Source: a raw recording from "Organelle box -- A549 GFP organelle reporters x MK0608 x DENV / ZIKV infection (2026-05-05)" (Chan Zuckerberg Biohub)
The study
Live human lung adenocarcinoma A549 cells carry one GFP organelle marker and one mCherry virus reporter. Wells combine MK-0608, an inhibitor of viral genome replication, or its solvent DMSO with no infection, DENV or ZIKV.

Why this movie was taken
It is one of 16 fields of well D2, uninfected with DMSO, the vehicle and no-virus control; fields may overlap and are not independent replicates. Nobody chose it for what it shows. Four panels of one field: top left, GFP-G3BP1 (stress granule marker), maximum projection that may not span the whole cell depth; top right, label-free phase, one plane; bottom left, mCherry pAL40 (DENV infection sensor); bottom right, merge, GFP green and mCherry magenta. From general knowledge, such sensors are anchored in the endoplasmic reticulum and move into the nucleus once viral protease cuts them. Spinning-disk confocal, 0.353 µm per pixel, four frames at 0, 6, 12 and 18 h after the first. Cells can move, divide or detach unseen between frames. Fluorescence is reduced in size, fixed contrast, gamma 0.7; bright parts can saturate. No bleaching, drift or focus correction.

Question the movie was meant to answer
Without virus or antiviral, how are G3BP1 and the sensor distributed, and do they, or the cells' number and shape, change over 18 h?

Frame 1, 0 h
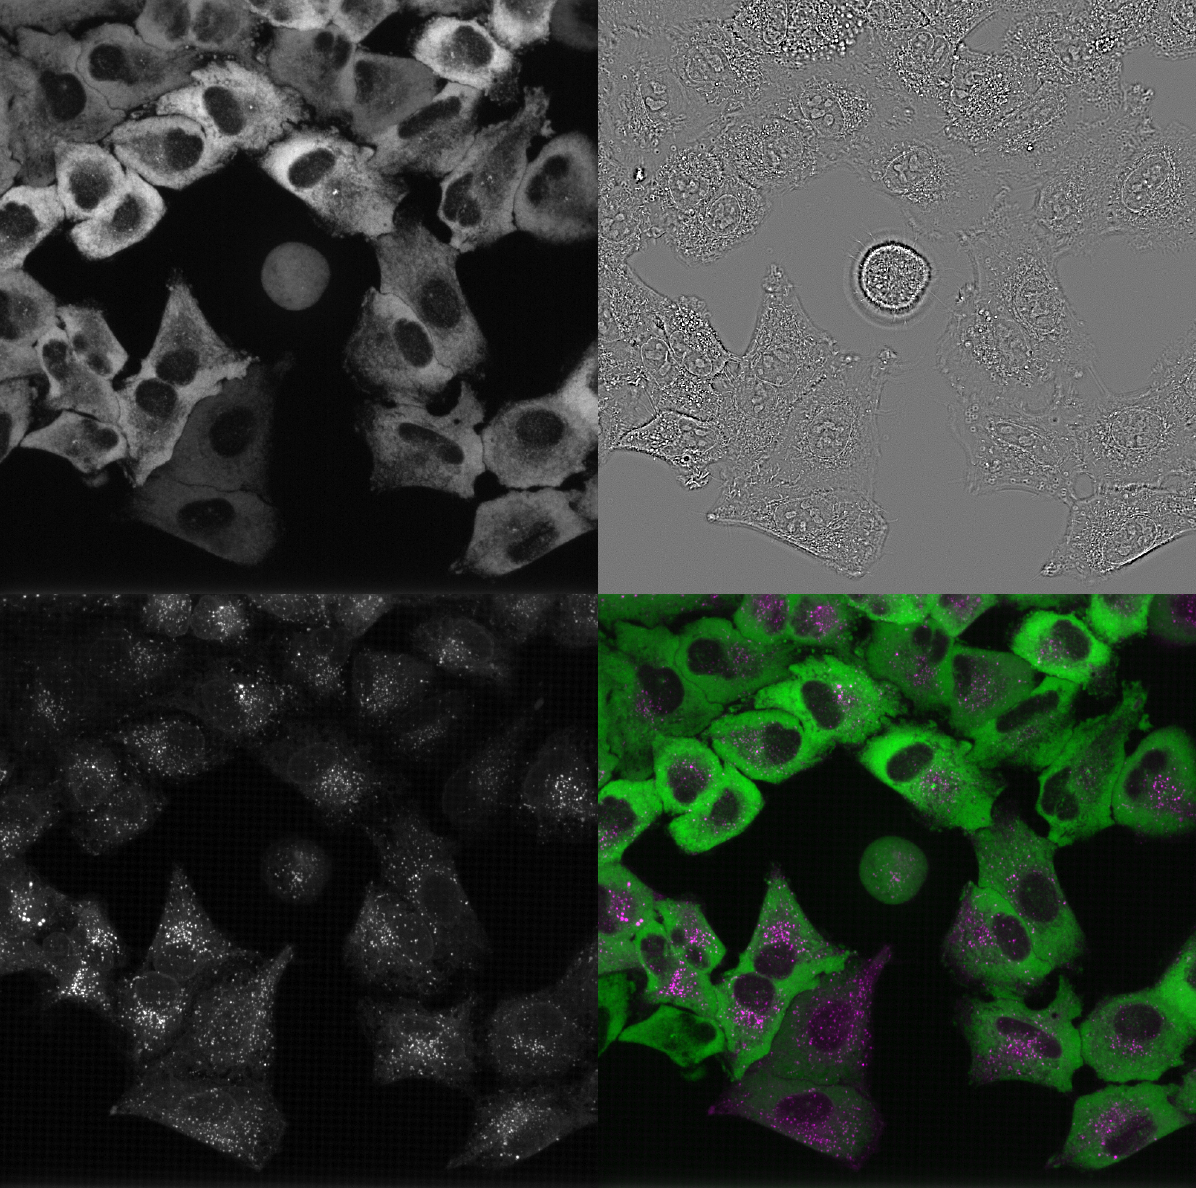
These A549 cells are unstressed and uninfected, and both reporters are near their resting state. G3BP1 is an RNA-binding protein that normally stays dispersed in the cytosol. When translation initiation stalls, it condenses with untranslated mRNA into stress granules. Here it fills the cytoplasm smoothly and leaves the nuclei dark, with only a few tiny bright specks, so there is no widespread granule assembly. Its level differs severalfold between neighbours, probably because of uneven reporter expression.

The DENV sensor should stay tethered to the ER until viral protease frees it to enter the nucleus. Nuclei lack a strong sensor signal, as expected without protease. Yet much of the mCherry sits in puncta clustered beside the nucleus over a faint cytoplasmic haze. These may be lysosomes, where mCherry resists degradation, or sensor aggregates; no marker here distinguishes them.

The cells form spread, flattened islands around open substrate, leaving room to migrate and divide. One cell in the gap has rounded up, and its G3BP1 is uniform with no dark nucleus. This suggests mitosis after nuclear envelope breakdown, although a detaching cell could also round up. The next 18 h test whether this baseline holds as the culture grows in vehicle alone.

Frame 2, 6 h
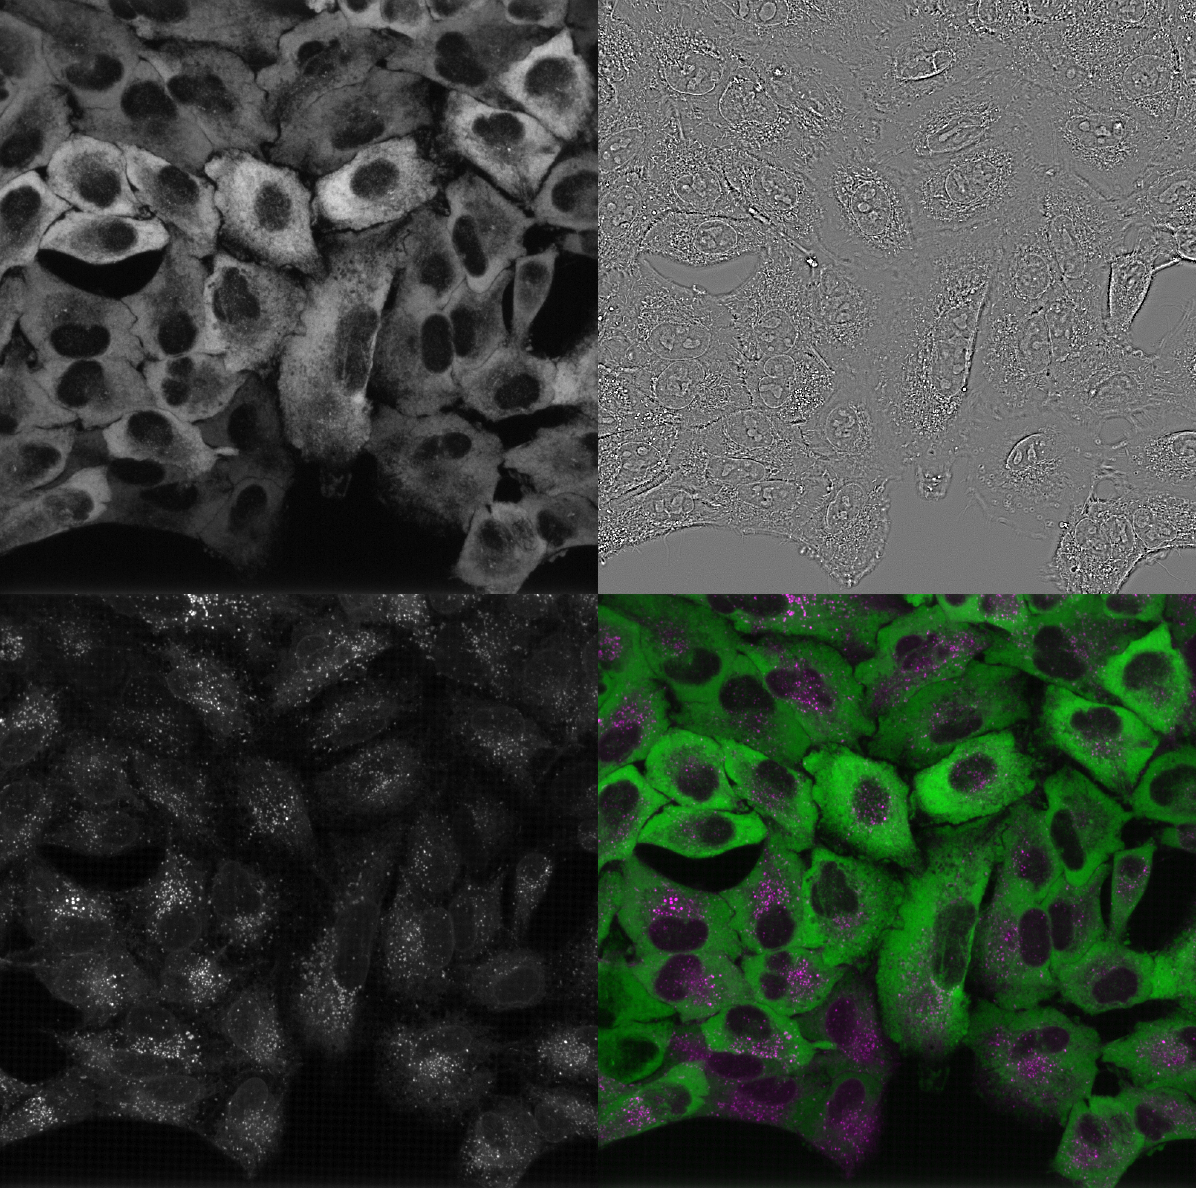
The A549 cells have closed most of the central gap, spreading and migrating into open substrate as epithelial cells do when they have a free edge. More nuclei now occupy the field, so division, immigration or both added cells; 6 h steps cannot separate them. The rounded cell is gone from its place. It may have divided and its daughters flattened, but respreading or detachment would look the same. A large, elongated cell now lies near that site, reaching toward the remaining gap, though its origin cannot be traced.

G3BP1 stays smooth and cytoplasmic without widespread granules, so this crowding and movement did not provoke a lasting stress response; brief granules could have been missed. Many cells look dimmer, probably because they are thinner or different cells have moved in.

The sensor still gathers in juxtanuclear puncta. Faint rims around some nuclei fit an ER-anchored pool continuous with the nuclear envelope, and no nucleus fills strongly, as expected without viral protease.

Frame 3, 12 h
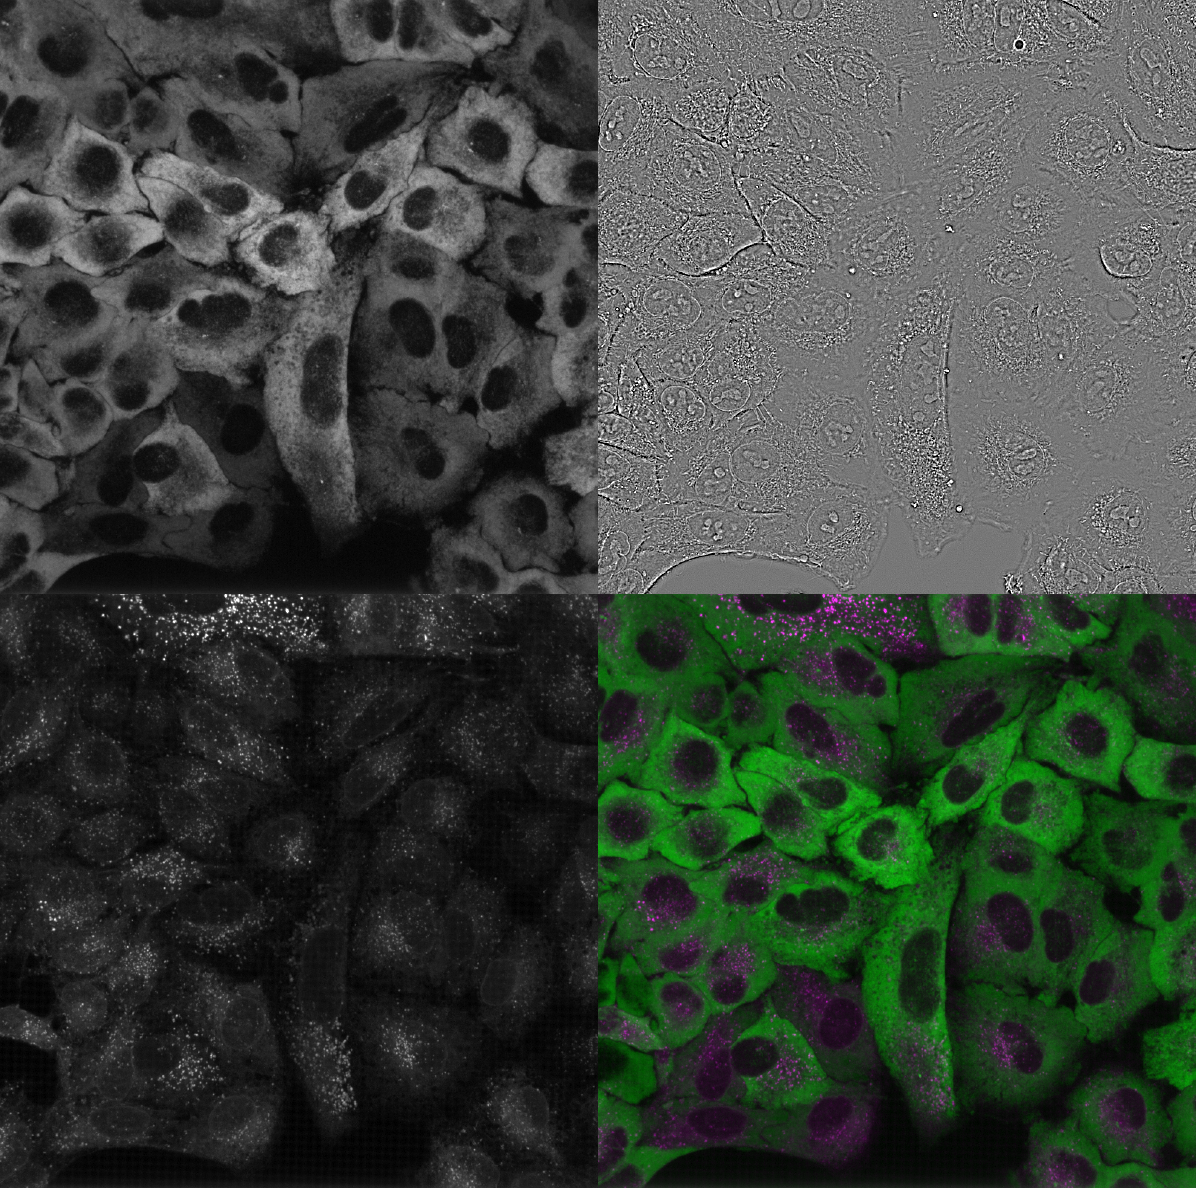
The A549 cells keep turning open substrate into a near-continuous sheet. The crescent-shaped gap on one flank has closed and the opposite one has shrunk to small holes, while the lower margin still has a free edge. The elongated cell has narrowed and reached further toward that edge, with a thin lamella at its tip and its sensor puncta mostly on that side of the nucleus, consistent with directed migration.

Where one G3BP1-rich cell sat near the centre, two smaller cells of similar brightness now lie side by side. They are plausibly daughters sharing inherited reporter, but neighbours could have moved in.

G3BP1 remains dispersed. Small dark holes in the elongated cell's cytosol are probably vesicles or lipid droplets excluding it, not granules.

A large cell now more fully in view at the upper border is packed with bright sensor puncta yet has a dark nucleus. Heavy puncta therefore do not signify sensor release into the nucleus, and should not be scored as infection.

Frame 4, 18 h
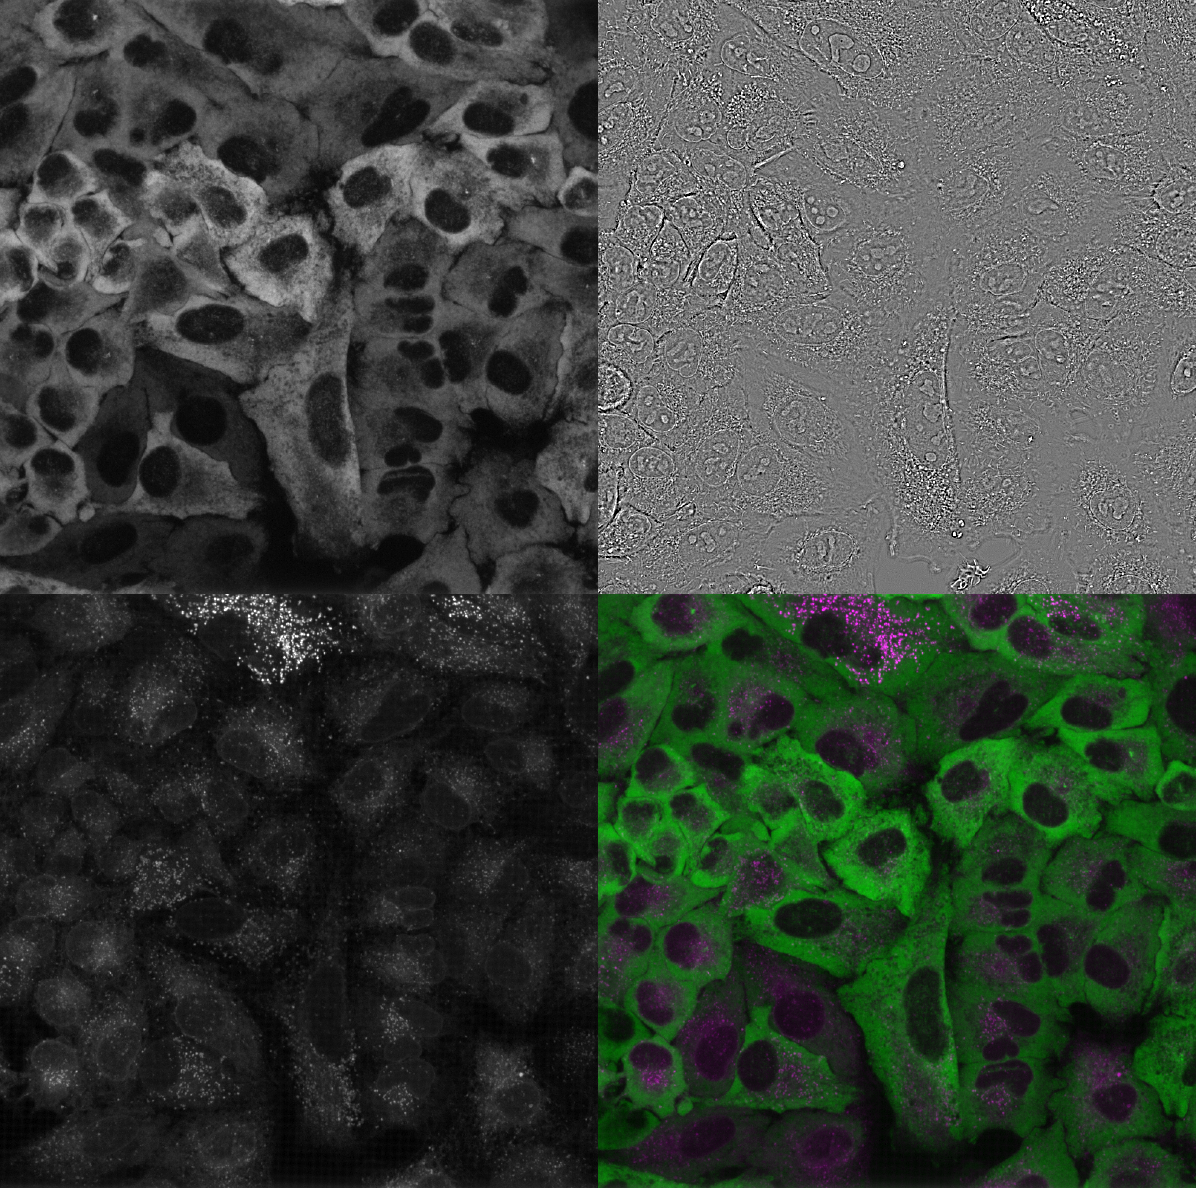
The A549 sheet is now nearly closed, and it is being packed with more, smaller cells as well as spread. Where a few larger G3BP1-rich cells lay on one flank, a tight cluster of smaller, similarly bright cells has appeared. This suggests divisions, though immigration remains possible; another cell at the field's border has rounded up, as a dividing or detaching cell would.

Beside the elongated cell, two large cells, one with a big oval nucleus and one with a lobed nucleus, have given way to four smaller cells. Thin borders separate the upper two and the lower two, with nuclei pressed near each border and a sensor cluster in each cell, as expected of two sister pairs. Each nucleus is paired, lobed or deeply grooved, so the divisions may have segregated chromosomes imperfectly. Lobed nuclei were already present at 0 h, however, and no DNA marker tests this.

Cells now cover most of the free edge at the lower margin. The elongated cell has broadened: its leading margin advanced only about 6 µm, against about 19 µm in the previous interval, while its nucleus moved some 14 µm the same way, so its body is catching up with a slowing front.

G3BP1 stays diffuse. The sensor stays in puncta and perinuclear rims without filling nuclei, but outside the puncta-rich upper cell its puncta are clearly dimmer than at 0 h while the cytoplasmic haze is unchanged. Dilution by division or turnover could do this, as could cells lying slightly off the focal plane. Neither widespread stress granules nor protease-like sensor release appeared at the sampled times.

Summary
These uninfected A549 cells closed open substrate and kept adding cells while both reporters kept their resting pattern. At 0 h they formed islands around gaps, with one rounded, probably mitotic cell. By 6 h spreading and migration had largely closed the central gap, and that cell was gone from its place. An elongated cell near the site extended toward the lower free edge through 12 h, then broadened as its front slowed and its nucleus moved up behind it. By 18 h the sheet was nearly continuous, with clusters of smaller cells and apparent sister pairs suggesting division, although immigration could also add cells.

G3BP1 condenses with untranslated mRNA when translation initiation stalls. Here it stayed dispersed in the cytosol with only rare specks, as expected without strong stress. The sensor, expected to be ER-anchored until viral protease cuts it, stayed as cytoplasmic haze, faint perinuclear rims and prominent puncta. No nucleus filled strongly, but most puncta dimmed.

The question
The movie answers this partly. In all four frames, G3BP1 is diffuse and cytoplasmic, with dark interphase nuclei, no widespread granules and no rise in speck density. The sensor remains cytoplasmic and punctate, without protease-like nuclear filling. Neither changes compartment. G3BP1 brightness in cells falls modestly; thinning, cell turnover, dilution by division, focus or bleaching could explain that. Outside the upper border, sensor puncta signal per cell area falls to about 40% of its 0 h value, while the haze holds, which argues against uniform bleaching. The decline varies among uninfected fields, so it is no fixed trend. Cell number, counted by eye including cut-off cells, rises from about 36 to 60. Open substrate falls from about 31% of the field to 11%, 6% and 4%, so most gap closure precedes 6 h; covered area per cell falls by about a sixth.

Six-hour sampling could miss brief granules and cannot separate division from movement. One field of one well cannot measure variability, and without a DMSO-free well it cannot isolate the vehicle's effect.

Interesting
1. Beside the elongated cell, two large cells at 12 h are replaced by four smaller ones at 18 h, each with a paired, lobed or grooved nucleus near a thin shared border. Two divisions with imperfect chromosome segregation could explain this, but lobed nuclei were already common at 0 h. I am confident of the shapes, moderately of the sister pairs, not of the cause. Imaging every 5–10 min with DNA and membrane markers would decide.

2. Sensor puncta load differs greatly between cells: one upper-border cell at 12 and 18 h is packed, yet its nucleus is dark, while puncta elsewhere dim. Puncta could be lysosomal mCherry, which stays fluorescent in lysosomes (PMC3931630), or aggregates reflecting high expression. I am confident of the difference, unsure of identity. Co-imaging LAMP1 and an ER marker, plus blotting for cleaved sensor, would test this.

3. The elongated cell's sensor puncta lie mainly on the side facing the free edge at 6, 12 and 18 h. This could reflect organelle polarity during migration; confidence is moderate for one cell. Golgi, centrosome and lysosome markers with tracking, then nocodazole, would test whether microtubules maintain it.

